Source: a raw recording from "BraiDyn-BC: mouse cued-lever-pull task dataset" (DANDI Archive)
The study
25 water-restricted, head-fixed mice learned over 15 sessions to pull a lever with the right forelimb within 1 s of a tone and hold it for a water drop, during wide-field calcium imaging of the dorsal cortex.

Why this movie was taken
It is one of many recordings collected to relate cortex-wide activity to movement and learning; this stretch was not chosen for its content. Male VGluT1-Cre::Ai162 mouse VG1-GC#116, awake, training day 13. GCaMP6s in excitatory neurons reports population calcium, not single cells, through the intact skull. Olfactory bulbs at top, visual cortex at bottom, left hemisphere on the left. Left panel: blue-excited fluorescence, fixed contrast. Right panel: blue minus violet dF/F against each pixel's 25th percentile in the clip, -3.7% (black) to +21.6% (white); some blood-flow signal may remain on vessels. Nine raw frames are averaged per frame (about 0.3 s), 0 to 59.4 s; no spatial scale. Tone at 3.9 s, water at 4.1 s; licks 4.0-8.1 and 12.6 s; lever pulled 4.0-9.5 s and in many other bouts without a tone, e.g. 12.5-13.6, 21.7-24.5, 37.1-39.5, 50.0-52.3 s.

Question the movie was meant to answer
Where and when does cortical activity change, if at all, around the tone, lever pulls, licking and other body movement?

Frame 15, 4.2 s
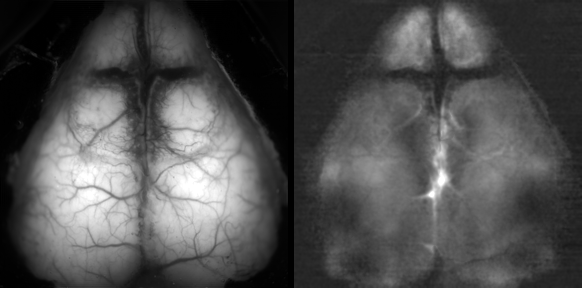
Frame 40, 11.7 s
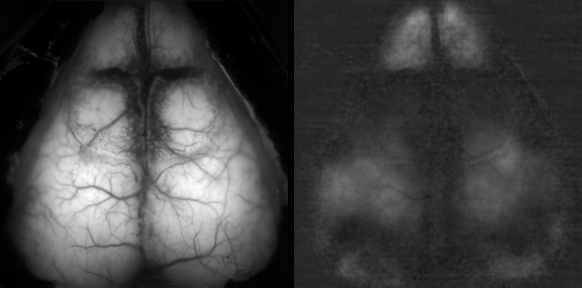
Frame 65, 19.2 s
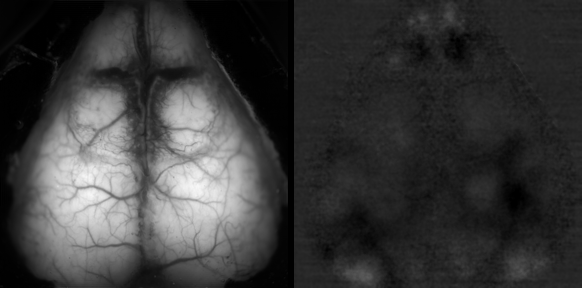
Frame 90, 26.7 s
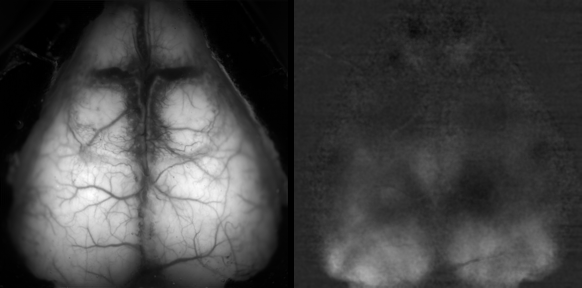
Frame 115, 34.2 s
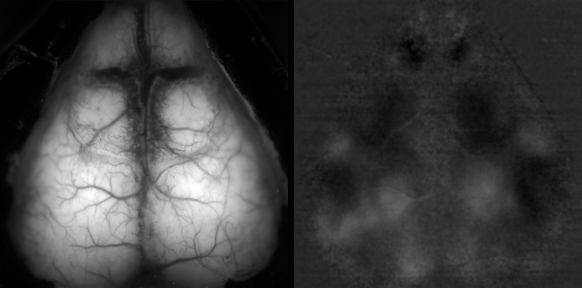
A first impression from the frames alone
Midline veins flash at the onset of vigorous pulls, sometimes before limb cortex activates, and always at the same two foci. Seen: the sinus and its tributaries become the brightest midline structures at 4.2-4.8, 16.8, 27.0, 37.2 and 45.3 s. The same two points are brightest each time. At 37.2 s limb cortex is not yet distinct, and at 57.6 s the left vein is already lit while limb cortex is dark. From the notes: flashes fall at pull onset, the veins brighten 23-30% in uncorrected fluorescence, and no in-plane shift is measurable. Established: blood absorbs the excitation and emission light, and neurovascular dilation normally lags activity by about a second and increases absorption. Inference: veins are briefly emptied or compressed as the body tenses, perhaps most where tributaries enter the sinus. This could be a rapid mechanical link between posture and brain venous volume. Axial brain movement is the main alternative.

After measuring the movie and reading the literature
Midline brain veins briefly brighten as mice pull
At the start of some lever pulls, and sometimes without one, the large veins on the midline of the mouse brain brighten for about a second or less, most likely because they briefly hold less blood; a similar early loss of blood from these veins is already published for mice that start to run.

What could not be tested comes first: there is no pressure, muscle, vessel-diameter, reflectance or axial record, and no full-rate violet trace. The cause is therefore open. One test went against the claim: the vein leads limb cortex only in this mouse.

When this mouse begins some of its pulls, the large midline veins briefly turn brighter. The left junction vein gains 11-31% over neighbouring tissue in eight events, including one the first reader missed. All eight fall near a pull onset, but only 8 of 18 onsets have a flash. The same junction is strongest in 8 of 8. Sixty lateral dark-vessel sites change by 0.2% on average at those frames.

Uniform blur, shift and zoom reproduce neither size nor map, yet frame sharpness falls about 1% with the flash, and a local tilt remains possible. The violet channel, rebuilt from the two panels, also rises, by about a third of the blue. This points to blood rather than calcium, though blood absorbs violet more strongly and the smaller violet rise is unexplained. Excess brightening along one vein falls from 19% near the sinus to a few percent about 30 pixels out. Across all dark vessels the far bin is lower than the near one in six of six movies, but the fall is uneven in three.

Five of five other movies show midline brightening. It is tied to pull onset beyond chance in three, and not in the other two, where some flashes have no pull. Vein half-rise comes before limb cortex in 17 of 17 events in this mouse, by 0.03-0.46 s, but in only 3 of 15 in three other mice, where limb cortex is often first by up to 0.66 s. Many of these differences are smaller than one frame.

Nine-frame averaging blurs timing and could hide order, but it cannot create a flash confined to veins. The baseline percentile and display limits only scale or clip it. The authors' motion correction leaves at most 0.14 pixel, though raw motion is unknown. The excerpt is one minute per session, so rates should not be generalised.

The supportable claim is that these veins in the four mice counted probably hold less blood for about a second or less, often around movement. Nearest known is the early haemoglobin fall in sagittal-sinus draining veins at running onset; most dural vessels also constrict during locomotion. The source passages read do not mention it. What is left as new is the pulling task and the concentration at one repeated junction. Practically, midline signal in this simple subtraction should not be read as neural activity.

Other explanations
1. Defocus or axial movement (0.12). For whole-image blur: simulated 0.8 and 1.2 px give 5.7% and 10.5% at the vein against 21% seen; map correlation is 0.09-0.25 over six movies; it predicts lateral dark vessels brighten more than midline ones, and the reverse is seen in 6 of 6, though narrowly in rec_16131101 (1.43 v 1.28). Sharpness does fall about 1% and correlates -0.61 with the flash; vein brightening itself could cause that, but this was not separated. Local movement or tilt under the sinus is not excluded.
2. In-plane shift or scale (0.03). Residual at most 0.14 px; 0.3 px shift gives 3.4%, 0.5% zoom gives 1.7% at the vein. Raw shifts before the authors' correction are unavailable.
3. Oxygenation change in venous blood (0.12), alone or with emptying. It could explain blue greater than violet; untested.
4. Neuronal calcium (0.03). It would not follow vessel shape, and violet also rises.
5. Ordinary dilation about 1 s after activity. Rejected for sign and timing: dilation should darken the vein, and the largest delay after limb cortex was 0.66 s.

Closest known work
PMC11931294 (Eyre 2025; opened) is nearest: awake head-fixed mice; total haemoglobin falls early in large draining veins of the sagittal sinus at running onset, before the cortical rise, and also in meningeal veins. Same: vessels, sign, movement onset. Differs: running, a somatosensory field, haemoglobin spectroscopy, 40 mice; the passages read describe no focus at the sinus entry. Left as possibly new: lever-pull setting, recurrence at one junction in 8 of 8 flashes, steep gradient on one vein.
PMC4181491 (Gao and Drew abstract; opened): most dural vessels constrict during locomotion while pial vessels dilate. Same direction; no sinus data.
PMC4764666 (Gao and Drew 2016; tried, not open): known only through Eyre.
Garborg 2025 preprint (not opened, cited): abdominal coupling to brain motion, a lead only.
PMC9191662 (opened by word search): no match.

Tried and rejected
Vein leads limb cortex as a rule: rejected outside this mouse (3 of 15 events). Flash for every pull: rejected (8 of 18). Tone as trigger for the 3.9 s flash in rec_16130868: the vein is already up 13% in the frame that starts at 3.6 s, before or across the 3.8 s tone. Shift, zoom and uniform blur: rejected.
Distance gradient over all dark vessels: farthest bin lower than nearest in 6 of 6 movies, but not monotonic in three (main, rec_16130710, rec_16131101), and the far vessels are slightly less dark.
Posterior sinus violet was not used: display damping dominates at that brightness. In rec_16130948 the vein is dim (2436 units), so its violet is overestimated.
Limits of method: sites were picked by eye and then by greatest variability, not by timing; limb regions in other mice were placed by approximate coordinates, not an atlas.

